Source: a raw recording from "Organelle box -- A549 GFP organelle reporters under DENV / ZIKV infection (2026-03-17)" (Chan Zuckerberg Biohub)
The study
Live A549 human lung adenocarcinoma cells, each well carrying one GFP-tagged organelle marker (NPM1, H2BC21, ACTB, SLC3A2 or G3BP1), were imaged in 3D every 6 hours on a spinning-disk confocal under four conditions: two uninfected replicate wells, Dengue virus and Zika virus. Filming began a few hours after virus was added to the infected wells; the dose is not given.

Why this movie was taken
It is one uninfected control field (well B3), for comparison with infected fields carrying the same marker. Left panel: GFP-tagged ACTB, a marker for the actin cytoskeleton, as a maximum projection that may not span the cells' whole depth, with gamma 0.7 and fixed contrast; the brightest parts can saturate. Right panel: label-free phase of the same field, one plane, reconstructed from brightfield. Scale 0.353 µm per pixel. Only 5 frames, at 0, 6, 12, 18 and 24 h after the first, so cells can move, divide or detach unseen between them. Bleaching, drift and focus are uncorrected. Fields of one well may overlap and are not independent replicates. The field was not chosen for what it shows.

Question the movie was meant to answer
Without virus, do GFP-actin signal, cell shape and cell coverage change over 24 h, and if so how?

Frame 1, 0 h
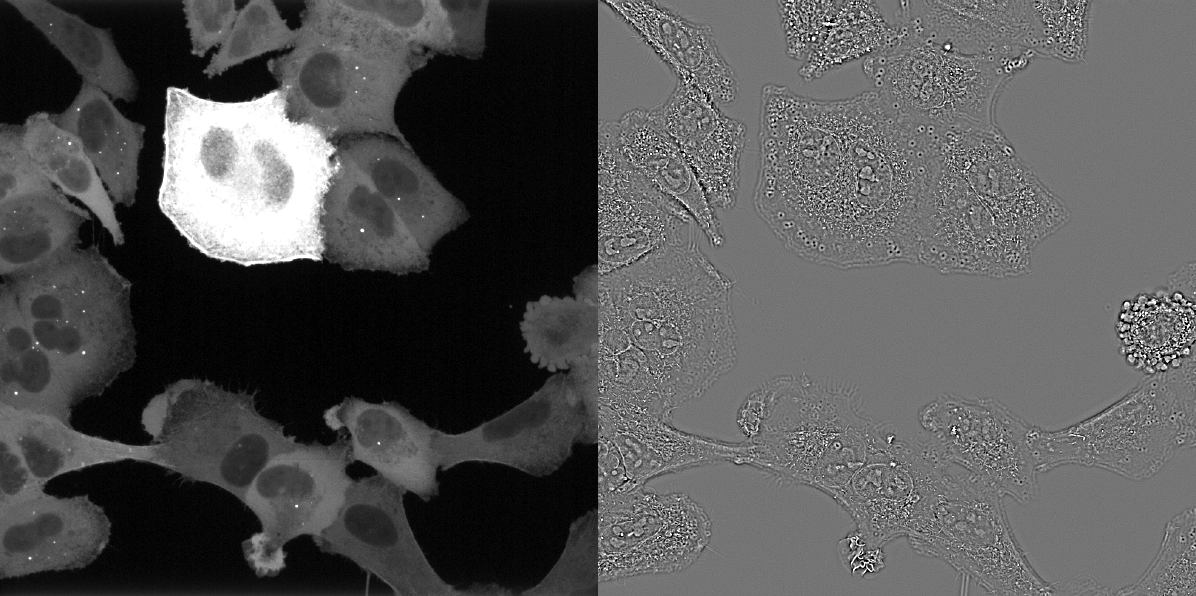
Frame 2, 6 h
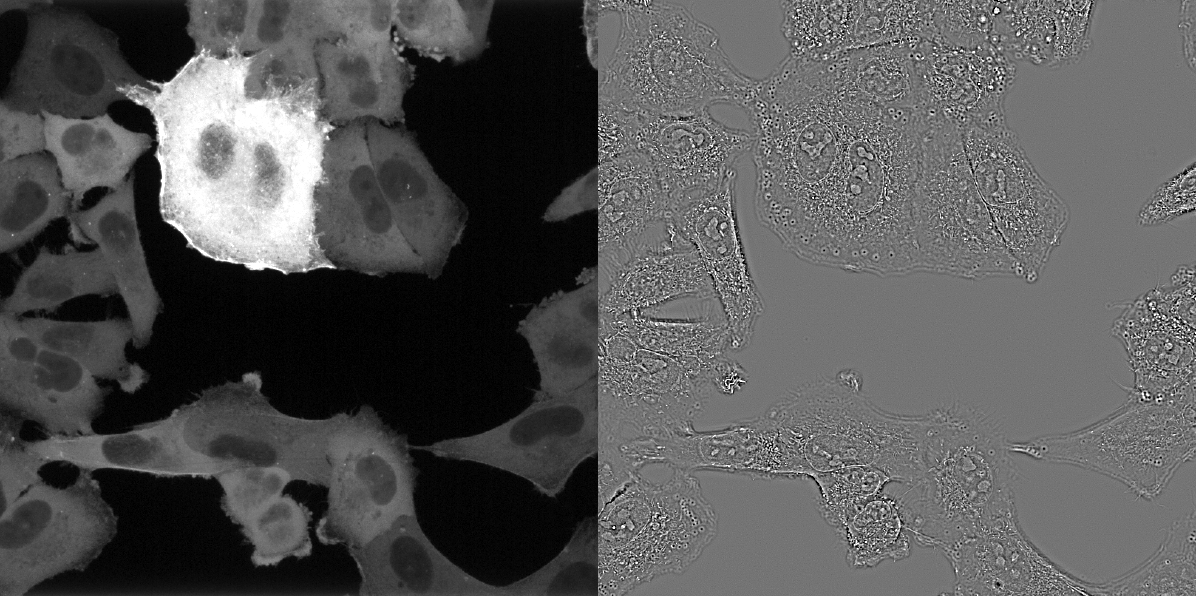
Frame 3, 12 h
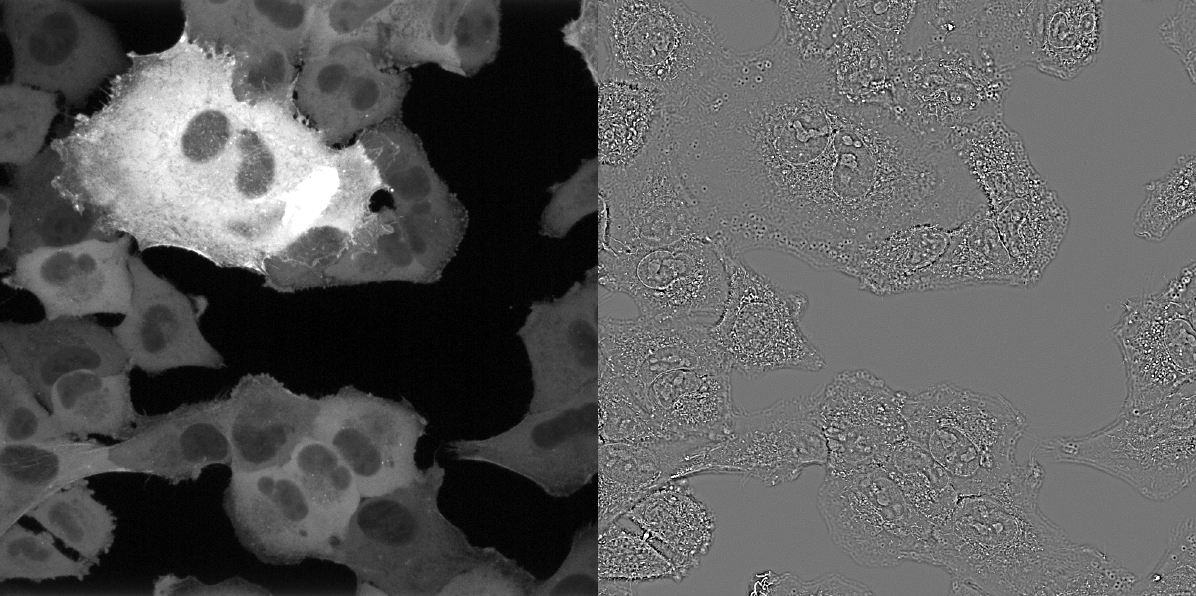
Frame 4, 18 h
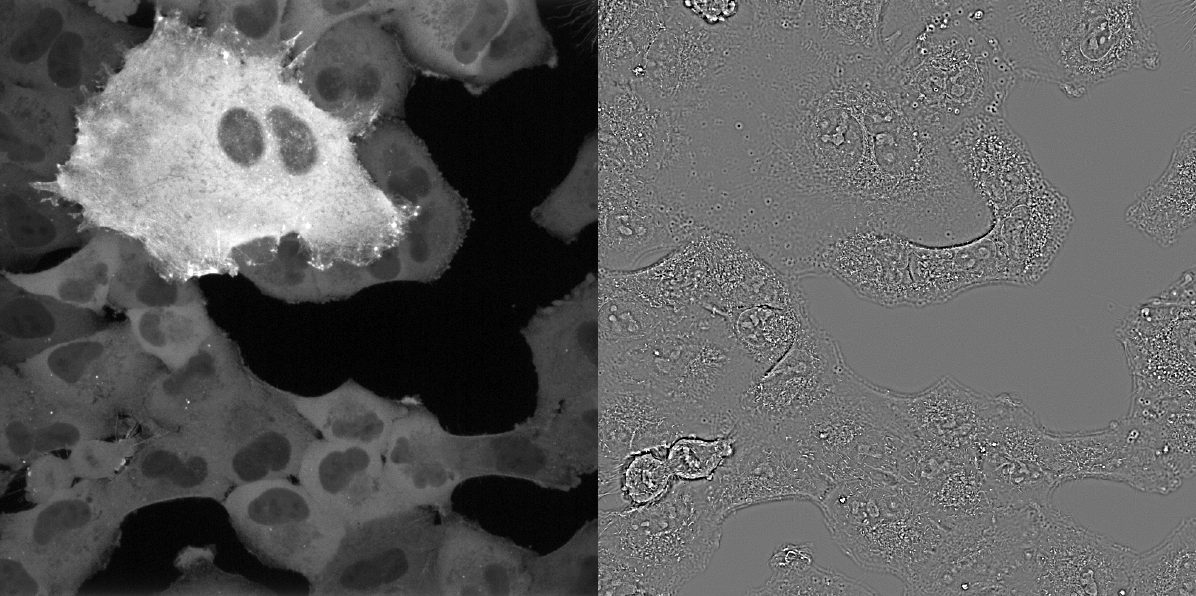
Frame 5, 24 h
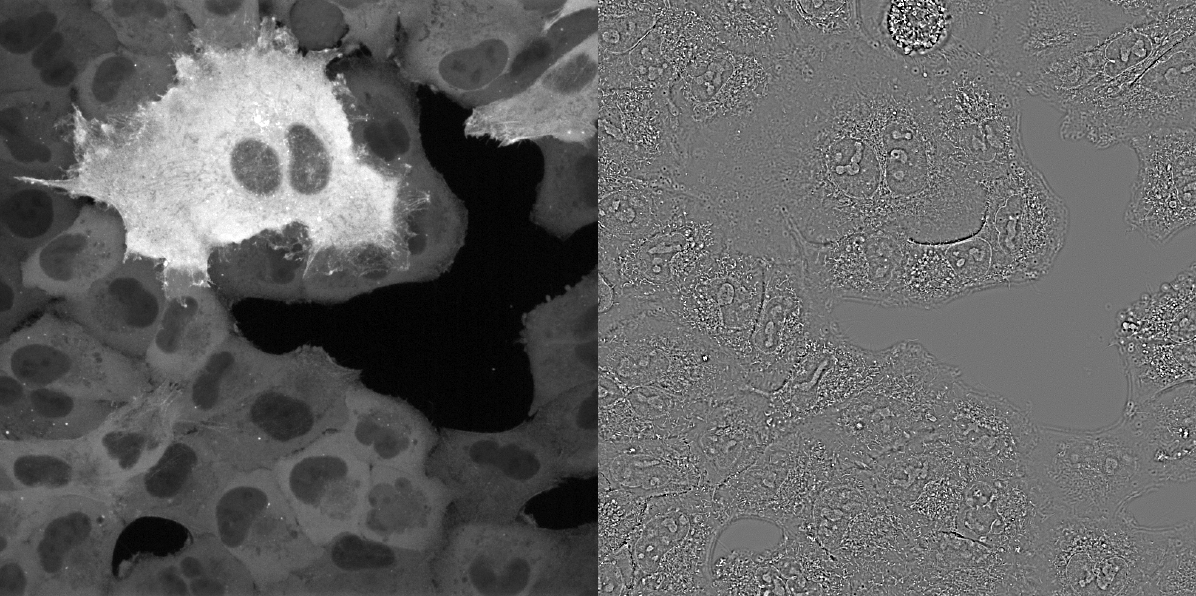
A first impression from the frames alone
The brightest cell's edge type follows what it touches: smooth actin bundle on bare substrate, spiky protrusive fringe over neighbours. At 0 h the free edges carry a continuous bright bundle, while the margin against the neighbour is ragged. At 6 h the upper margin that reaches neighbours becomes ragged and meshy, while the free lower edge keeps its bundle. At 12 h both ends overlapping cells are spiky and the remaining free lower edge is still bundled. By 18 h the lower edge partly overlaps cells and has turned spiky. Contact inhibition of locomotion normally suppresses protrusion at cell contacts, so protrusion mainly where the cell meets others is the opposite of the simple expectation. Inference: this cell may have weak contact inhibition, perhaps linked to high tagged actin, its binucleate state or its size, and may use neighbours as a substrate. Only this cell is bright enough to show the rule.

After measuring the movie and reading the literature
Bright cancer cell frays where it touches neighbours
In one very bright lung cancer cell, the outline was smoother where it faced empty dish than where it met or covered other cells in all four frames that could be compared, but only 4 of 11 bright-cell frames in other movies clearly showed the same and 3 showed the reverse.

The tests that would decide the mechanism cannot be run here: imaging every minute or two, a membrane marker, the z-stack and junction stains. The one test of 'protrusion mainly towards neighbours' that could be run came out against it. In the first two of four intervals free edges advanced while contact edges drew back; in the third both advanced about equally, and in the fourth both retreated. Drift is uncorrected. Weak contact inhibition, and any link to tagged actin, two nuclei or size, is therefore not supported.

What is seen is narrower. In one very bright binucleate A549 cell, the margin was rougher where it met or overlapped neighbours than where it faced bare dish in 4 of 4 comparable frames, about 2.6 to 5 times. The last frame has a very short free edge, and 24 h has none. The permutation test was below 0.05 in 8 of 12 frame-threshold combinations, uncorrected. Stretches that gained a neighbour roughened in 4 of 4 intervals, while those staying free changed little; one short stretch that lost contact smoothed. Some stretches were already rougher before contact, roughness also changed without any change of contact, and matching was by nearest point, not tracking.

The smooth bundle is partial. It is visible at 0-12 h, but only 8-26% of the free rim was clearly brighter than the interior, and 45% of the cell was saturated at 0 h. Its free edge was smoother than dim cells' free edges at 0 and 6 h, but rougher at 12 and 18 h.

Outside this cell the rule is inconsistent: 4 of 11 bright-cell frames agree, 4 are equal and 3 reverse, although a clear visual repeat exists. Dimmer cells lean towards rougher contacts, but their outlines are unreliable.

Could the projection have made it? Partly. A maximum projection merges dorsal ruffles and a neighbour's own spikes with the margin and cannot say which cell is on top. Adding dim-cell texture to free edges left them below real contact in 9 of 9 settings, but came close in one; true overlap was not simulated. Gamma was undone, clipping was not.

The likely explanation, inferred, is ordinary: an incompletely epithelial carcinoma cell with smooth open edges and overlapping projections or trailing fibres at contacts. The nearest opened paper, PMC7918886, already describes continued protrusion and overlapping lamellae at contacts of mesenchymal cells; PMC8265563 describes cryptic lamellipodia. What is left is both edge types coexisting in one A549 cell. The record has no paper.

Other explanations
1. Retraction fibres or tethers as the main cause (about 22%). For: just over half of contact points retreated by more than 5 px from 0 to 12 h, and thin strands are seen at 24 h. Against: newly contacted stretches became ragged while free edges advanced, and at 12-18 h contact edges advanced 13 px and were ragged. Six-hour gaps leave it open. 
2. Projection, threshold or display artefact (about 8%). Synthetic neighbour texture left free edges below real contact in 9 of 9 settings, but raised roughness noticeably in 3 (0 h: 0.32 to 0.49 and 0.16 to 0.27; 12 h, threshold 0.3: 0.69 to 1.07 vs 1.25 for contact). It did not mimic real three-dimensional overlap: a maximum projection can fold dorsal ruffles or a neighbour's own spikes into the margin. Saturation can hide fine structure. Visible spikes brighter than neighbours speak against a pure artefact. 
3. Time, brightness or confluence (about 8%): free roughness rises 0.16 to 0.56 from 0 to 12 h as saturation falls from 45% to 5.5%. Against: the contrast is within single frames. 
4. Special loss of contact inhibition from tagged actin, two nuclei or size (about 2%): untested, one cell. 
5. Edge curvature alone: contact exceeds free in concave, straight and convex classes at 0, 6, 12 h, though narrowly for straight at 12 h (0.89 vs 0.74) and with only 11 straight contact pixels at 0 h.

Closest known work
Nearest: PMC7918886 (opened in passages; review). Epithelial cells stop protruding at contacts (contact paralysis), while mesenchymal cells keep forming protrusions there and have overlapping lamellae; the text and captions of Fig. 1E,F describe this (figure not seen). Same: protrusive, overlapping margins at contacts. Differs: no comparison of free bundle with contact fringe within one A549 cell in the passages read; it lists A-549 among lines able to keep stable linear junctions. Left as new: only that both edge types coexist and convert in one A549 cell. 
PMC8265563 (opened; review): cryptic lamellipodia of follower cells in sheets. Same: protrusion in cell-covered places. Differs: sheets, Arp2/3 lamellipodia. 
PMC10173786 (opened): lamellipodia-like actin folds at MDCK junctions that can look like microspikes in thin section. Differs: mature monolayer, smaller scale. 
PMC2927909 (opened; review): contact inhibition is usually kept between cancer cells of one type and diminished or lost against normal cells. 
PMC5868805 (opened): lamellipodia and filopodia in new epithelial contacts. 
PMC11083118 (opened): unstable contacts in hybrid EMT cells; no matching edge rule in the passages read. 
PMC12527913 (abstract only): crawling at convex, purse string at concave edges.

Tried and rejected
A fixed grey threshold across edge types also showed rougher contact in this cell (free 0.20, 0.33, 0.65, 0.62 vs contact 0.85, 1.30, 1.52, 1.17 at 0, 6, 12, 18 h) but favours thin material over neighbours, so it was replaced by local background subtraction. Curvature as sole driver was rejected. Neighbour texture as full cause was mostly rejected by synthetic overlay. Pooling dim cells (median ratio 1.47 in 24 cell-frames of other movies) was set aside for unreliable outlines, a choice made after seeing the values. Registration for drift gave inconsistent shifts and was not used. Not done: blinded scoring of edges, and minute-scale or z-resolved checks (data unavailable).

